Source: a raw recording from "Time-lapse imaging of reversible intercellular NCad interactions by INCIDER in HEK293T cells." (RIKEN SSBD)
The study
The authors image INCIDER, an indicator of N-cadherin (NCad) binding between cells. The two partners of a dimerization-dependent GFP are inserted in the EC2 domain of mouse NCad and expressed in separate human HEK293T populations, which are then mixed. INCIDER-1 pairs NCad-GA with NCad-B1 and is designed to fluoresce green where the two bind across cells.

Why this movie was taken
It follows live, untreated mixed cells from just after seeding, at 0, 30, 60, 90 and 120 min. EGTA was added at 120 min in the full experiment; that phase is not included. Top left: merge of INCIDER-1 (green, may include autofluorescence), mCherry-NLS marking NCad-GA cells (red) and miRFP670-NLS marking NCad-B1 cells (blue). Top right: INCIDER-1 alone, grey. Bottom left: DIC. Bottom right: fluorescence over DIC. Channel labels are inferred from the laser lines and paper. Nuclear markers are not confined to nuclei; blue, and slightly red, saturate in the brightest cells. Single confocal plane; each panel is 132 µm wide. Focus differs between frames (0 to -11.3 µm), which can change apparent brightness and shape; frames are not aligned. Fluorescence is smoothed, with fixed contrast per channel.

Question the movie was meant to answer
Does the INCIDER-1 signal change over two hours after seeding, and if so, where and when?

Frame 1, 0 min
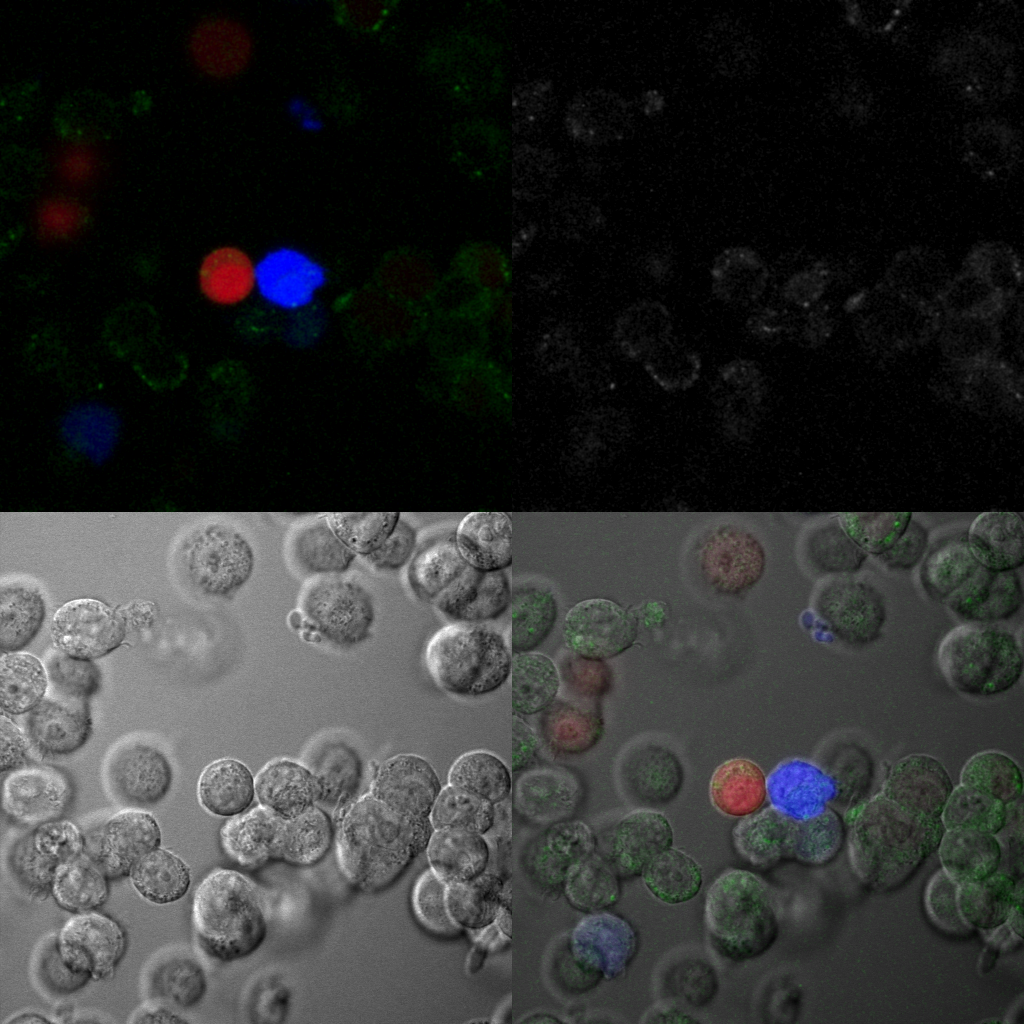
N-cadherin holds cells together by binding across the gap between two membranes. In other work, Ca²⁺ stiffens its extracellular domains and the outermost ones on opposing cells swap strands, and contacts then grow as cadherins gather and couple through catenins to actin. INCIDER-1 shares the two partners of a dimerization-dependent GFP between two HEK293T populations: GA, which should be nearly dark alone, sits in the EC2 domain of NCad on mCherry-NLS cells, and B1 on miRFP670-NLS cells. Only a mixed contact should bring them together and light up, so the test is whether, and how fast, new contacts do so.

The cells have just settled: DIC shows them rounded, unspread, single or in loose clumps. One strongly mCherry-positive cell lies beside a strongly miRFP670-positive cell, but they have not yet built a shared border. Both outlines are still convex and come within about 1 µm at their nearest point, with no INCIDER-1 line between them. Either the membranes have not met in this plane, or they have barely apposed and too few cadherins have bound to be detected.

The faint signal elsewhere, as specks and partial rims, also appears on cells with little or no visible marker and on edges facing open medium. It is more likely autofluorescence or unpaired-reporter background than trans binding. This mixed pair is the clearest place to watch.

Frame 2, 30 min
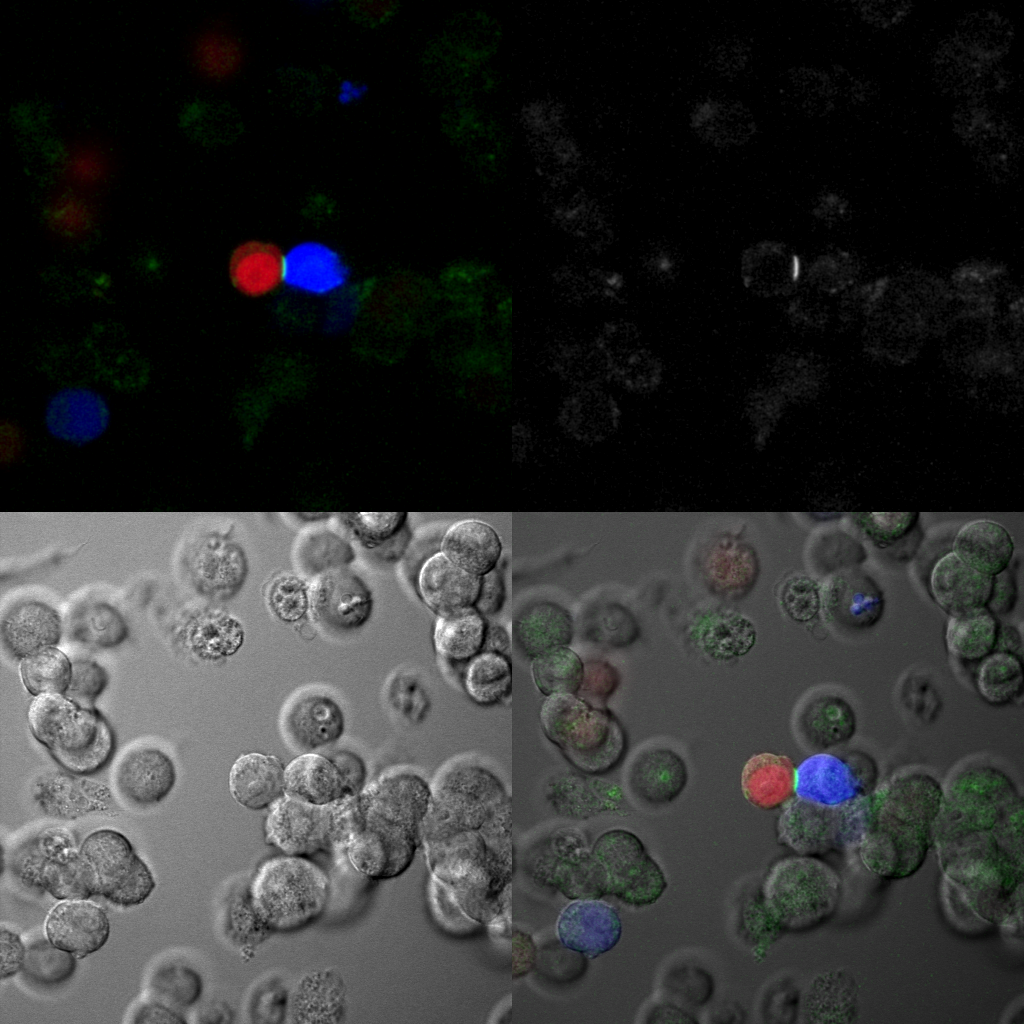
N-cadherin on the mixed pair has now bound across the contact. Within 30 min the mCherry-positive GA cell and the miRFP670-positive B1 cell have come closer and flattened against each other, and their new border carries a sharp INCIDER-1 line about 6 µm long. The rest of both surfaces stays faint, and so do other cell contacts in the clumps. That is what trans pairing of GA with B1 predicts; autofluorescence or a general rise in expression would not single out this border. A focus change could have hidden a weaker line at 0 min, but the background has not brightened along with it.

Away from this border both cells are still round, so contact formation and detectable binding fall in the same half hour, without spreading. Probably cadherins diffusing in each membrane are captured as they bind and accumulate here. In other dimerization-dependent reporters, the chromophore sits in the A copy, which is dim alone and brightens on pairing with B [PMC7865379], so the signal need not wait for new protein to mature.

The pair's clump has also met the larger clump next to it, closing a gap that was open at 0 min. The outer cells there carry only a trace of mCherry, and where they meet the B1 cell and its weakly miRFP670-marked neighbour there is only a faint, diffuse patch, not a line.

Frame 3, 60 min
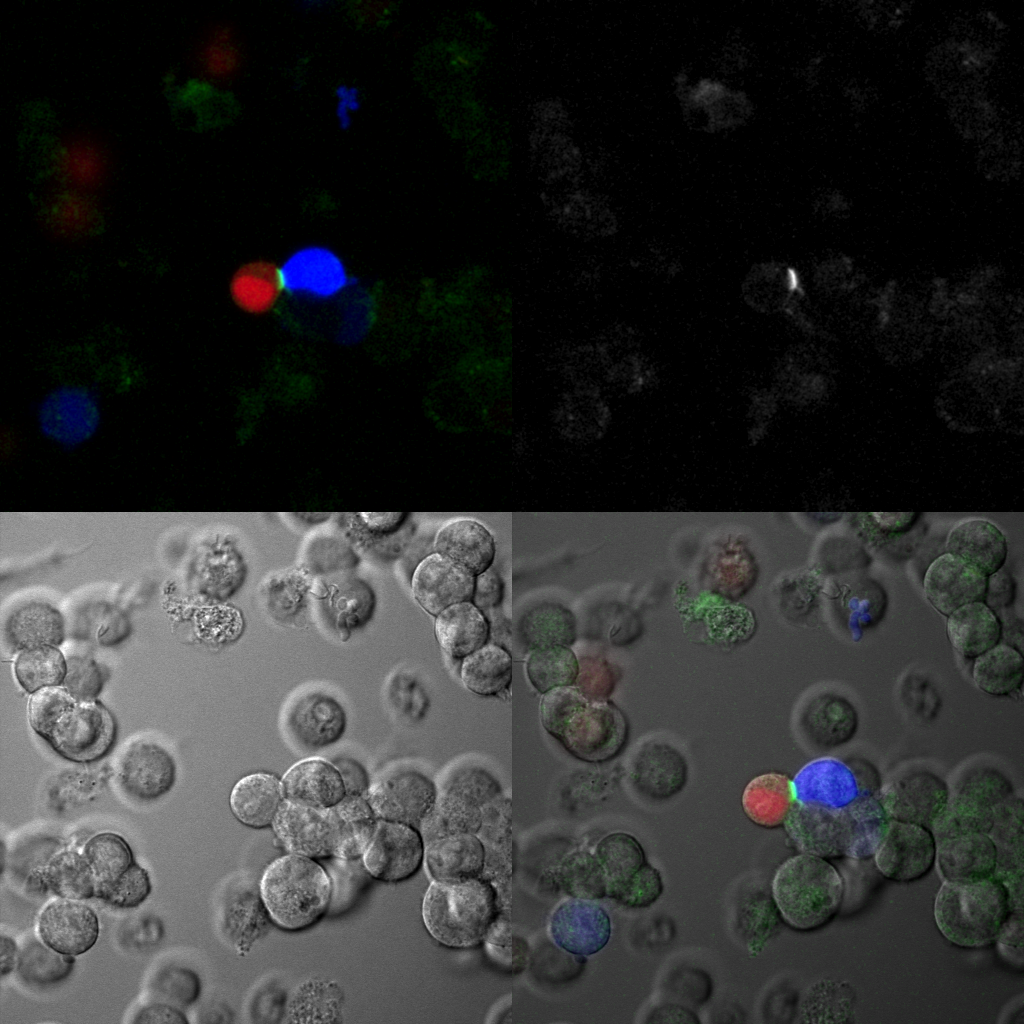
N-cadherin binding is strengthening at the mixed contact without spreading along it. The INCIDER-1 line is still about 6 µm long but is broader, and its total signal is roughly 1.7 times that at 30 min, while the faint signal on other cells has not risen. More paired cadherins have therefore probably gathered within the same border, though a tilted membrane or a different section through the contact could contribute. The mCherry-positive GA cell has shifted around its B1 partner by about 15°, and the line has turned with their shared border, so the signal follows the contact. The bound cadherins probably keep the pair together while the contact is remodelled, though exchange of molecules cannot be seen here.

A much fainter streak now runs from the line's lower end, where the GA cell nears the barely marked neighbour that sits below both partners. It could be the start of a second contact with very little B1, but it is close to background and could equally be that neighbour's own surface signal.

Elsewhere, a granular, fragmenting cell has brightened diffusely without a sharp border, more like autofluorescence of a dying cell than adhesion. Most cells remain round, so binding still precedes spreading.

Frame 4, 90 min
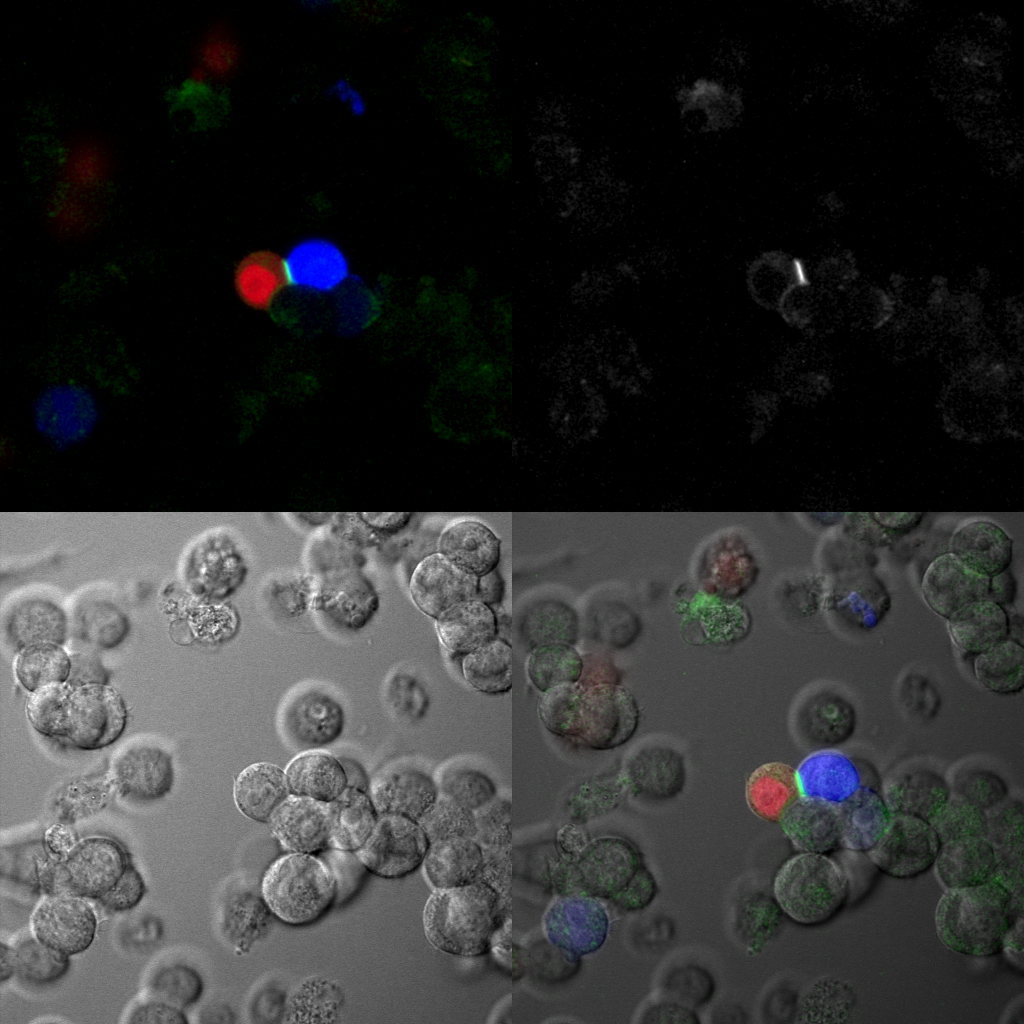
N-cadherin binding persists at the mixed contact, and the two membranes now meet along a straight interface. The INCIDER-1 line has lost the slight curve it had at 60 min and measures about 7 µm. Its total signal is within about 10% of that at 60 min, and the small gain in length is within what a focus change could give. The contact therefore reached nearly its present extent by 30 min, brightened by 60 min, and is now being maintained. A straight border fits two cells pulling with similar cortical tension while bound cadherins hold them together, but tension is not measured here.

The barely marked neighbour below now presses against the GA cell, whose outline is slightly indented there, yet no bright line has formed. This border is about twice as bright as the GA cell's free edge, but the neighbour's rim is just as bright where its edge faces open medium. Two faint surfaces lying together explain it better than GA-B1 binding. A similar faint rim outlines the outer edge of the weakly miRFP670-marked cell.

The degenerating cell remains diffusely bright and now has a clear bleb, supporting the autofluorescence reading.

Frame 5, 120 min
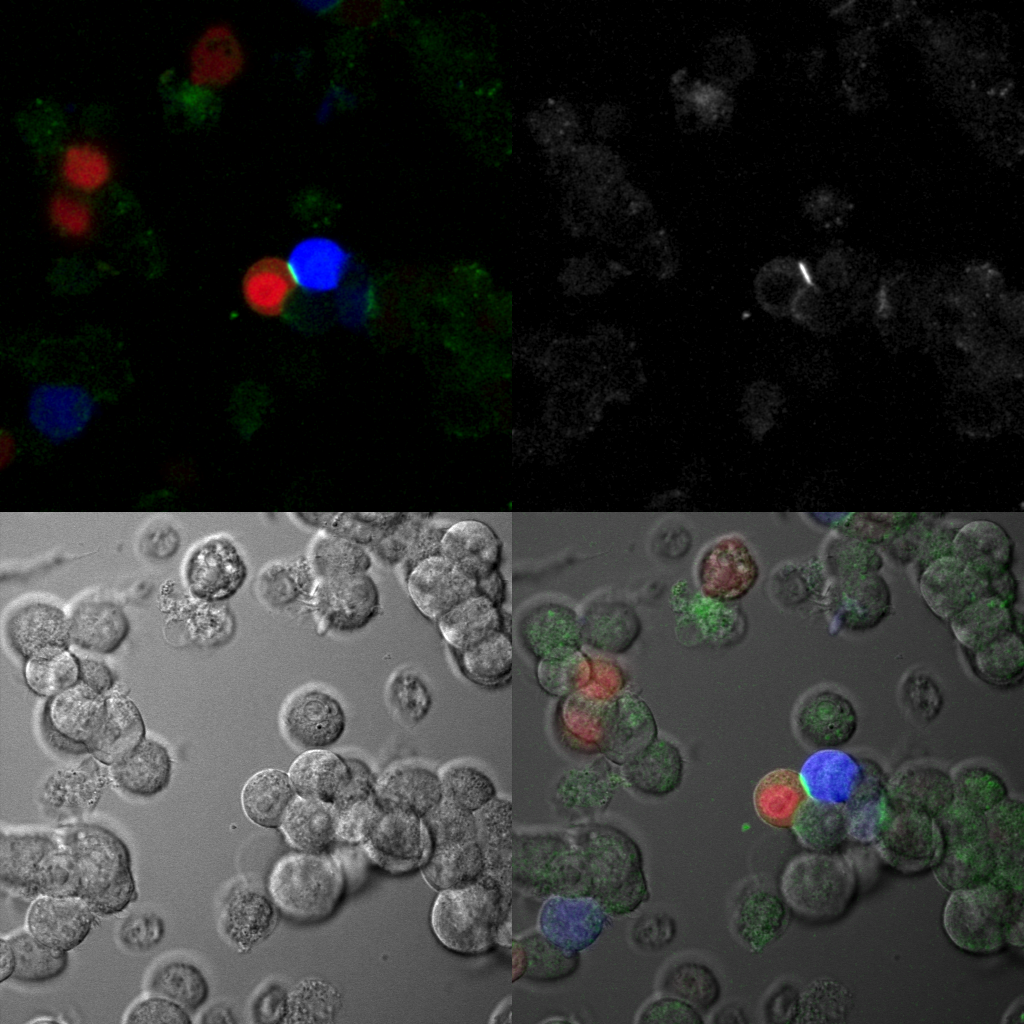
N-cadherin binding at the mixed contact lasts to the end of the untreated period. The INCIDER-1 line is still bright and sharp, 6.5-7 µm long, and has tilted further as the GA cell shifted around its B1 partner. Its length and total signal match those at 90 min. Across the movie, binding appeared between 0 and 30 min, strengthened by 60 min and then held roughly steady, probably because bound cadherins and cortical tension balance. In other work, wild-type N-cadherin junctions between mixed cells likewise persist once formed [PMC3847041].

A weaker, diffuse streak is now more distinct where the weakly miRFP670-marked cell meets its outer neighbour, where a faint rim lay at 90 min. That neighbour has a hint of mCherry, so this may be a second, low-expression GA-B1 contact. But the streak is far dimmer than the main line, and a patch almost as bright lay on that neighbour's free edge at 0 min, before the two cells met, so surface background remains possible.

Two mCherry-positive cells, now in better focus within another clump, show no line at their contacts, as expected without B1. Some clumps look tighter without lighting up; HEK293T cells' own N-cadherin, invisible here, could hold them, since it lets such cells aggregate within 30 min in Ca²⁺ [PMC5936767]. The starting point for EGTA is therefore one stable contact.

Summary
N-cadherin joins cells by binding across the gap between their membranes. INCIDER-1 should report this only where NCad-GA on an mCherry-marked cell meets NCad-B1 on a miRFP670-marked cell. At 0 min one such pair sat side by side, within about 1 µm and at most just touching, with no signal between them. By 30 min they had flattened together and a sharp INCIDER-1 line about 6 µm long marked their contact, while the rest of both surfaces stayed faint. By 60 min the line carried about 1.7 times the signal at little changed length. It then held steady at 90 and 120 min, 6.5-7 µm long, straightening by 90 min and turning as the GA cell moved around its partner. Binding therefore became detectable within half an hour, strengthened, and was maintained, probably by cadherins captured at the contact and coupled to actin, though neither step is visible. Both cells stayed largely round and unspread, so detectable binding did not require spreading. Other clumps held together without lighting up, possibly through the cells' own N-cadherin, which HEK293T cells express [PMC5936767].

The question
Yes, the signal changes: INCIDER-1 appears at the strongly marked GA-B1 contact between 0 and 30 min, brightens by 60 min, then stays roughly steady to 120 min. Signal on other cells did not rise from 30 to 60 min, so the brightening is local. Location is clear, because contacts between two mCherry-positive cells and contacts of weakly marked or unmarked cells do not form a comparable line. The answer is still partial. There is one convincing pair, the 30 min interval hides the exact onset and rate, and focus changes limit comparison of brightness or length. The cells also first came into full contact in the interval when signal appeared, so the delay between touching and binding is unknown. Without the EGTA phase, Ca²⁺ dependence and reversibility remain untested here.

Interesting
1. The contact stops at about half a cell diameter (roughly 14 µm), although its signal rises after its length is set. Cortical tension may limit its growth, or the cadherin supply may. The plateau is moderately certain; its cause is a guess. Z-stacks every minute, with blebbistatin or α-catenin loss, would test tension; varying expression would test supply.

2. A weaker streak borders the weakly miRFP670-marked cell and its faintly mCherry-marked outer neighbour, faint from 30 to 90 min after their clumps met and clearer at 120 min. It could be slow or low-expression binding. Confidence is low, because a similar patch lay on the neighbour's free edge at 0 min, before contact. Marker quantification, z-stacks and loss on EGTA would help.

3. Clustered miRFP670-positive fragments sit beside an otherwise unmarked cell at 0 min, overlie it from 30 to 90 min while changing shape, and are dim at its edge at 120 min. They may be remains of a dying B1 cell, stuck to it or engulfed. The overlap is clear but uptake is uncertain. A membrane dye with z-stacks, annexin V and a pH-sensitive label would distinguish these.

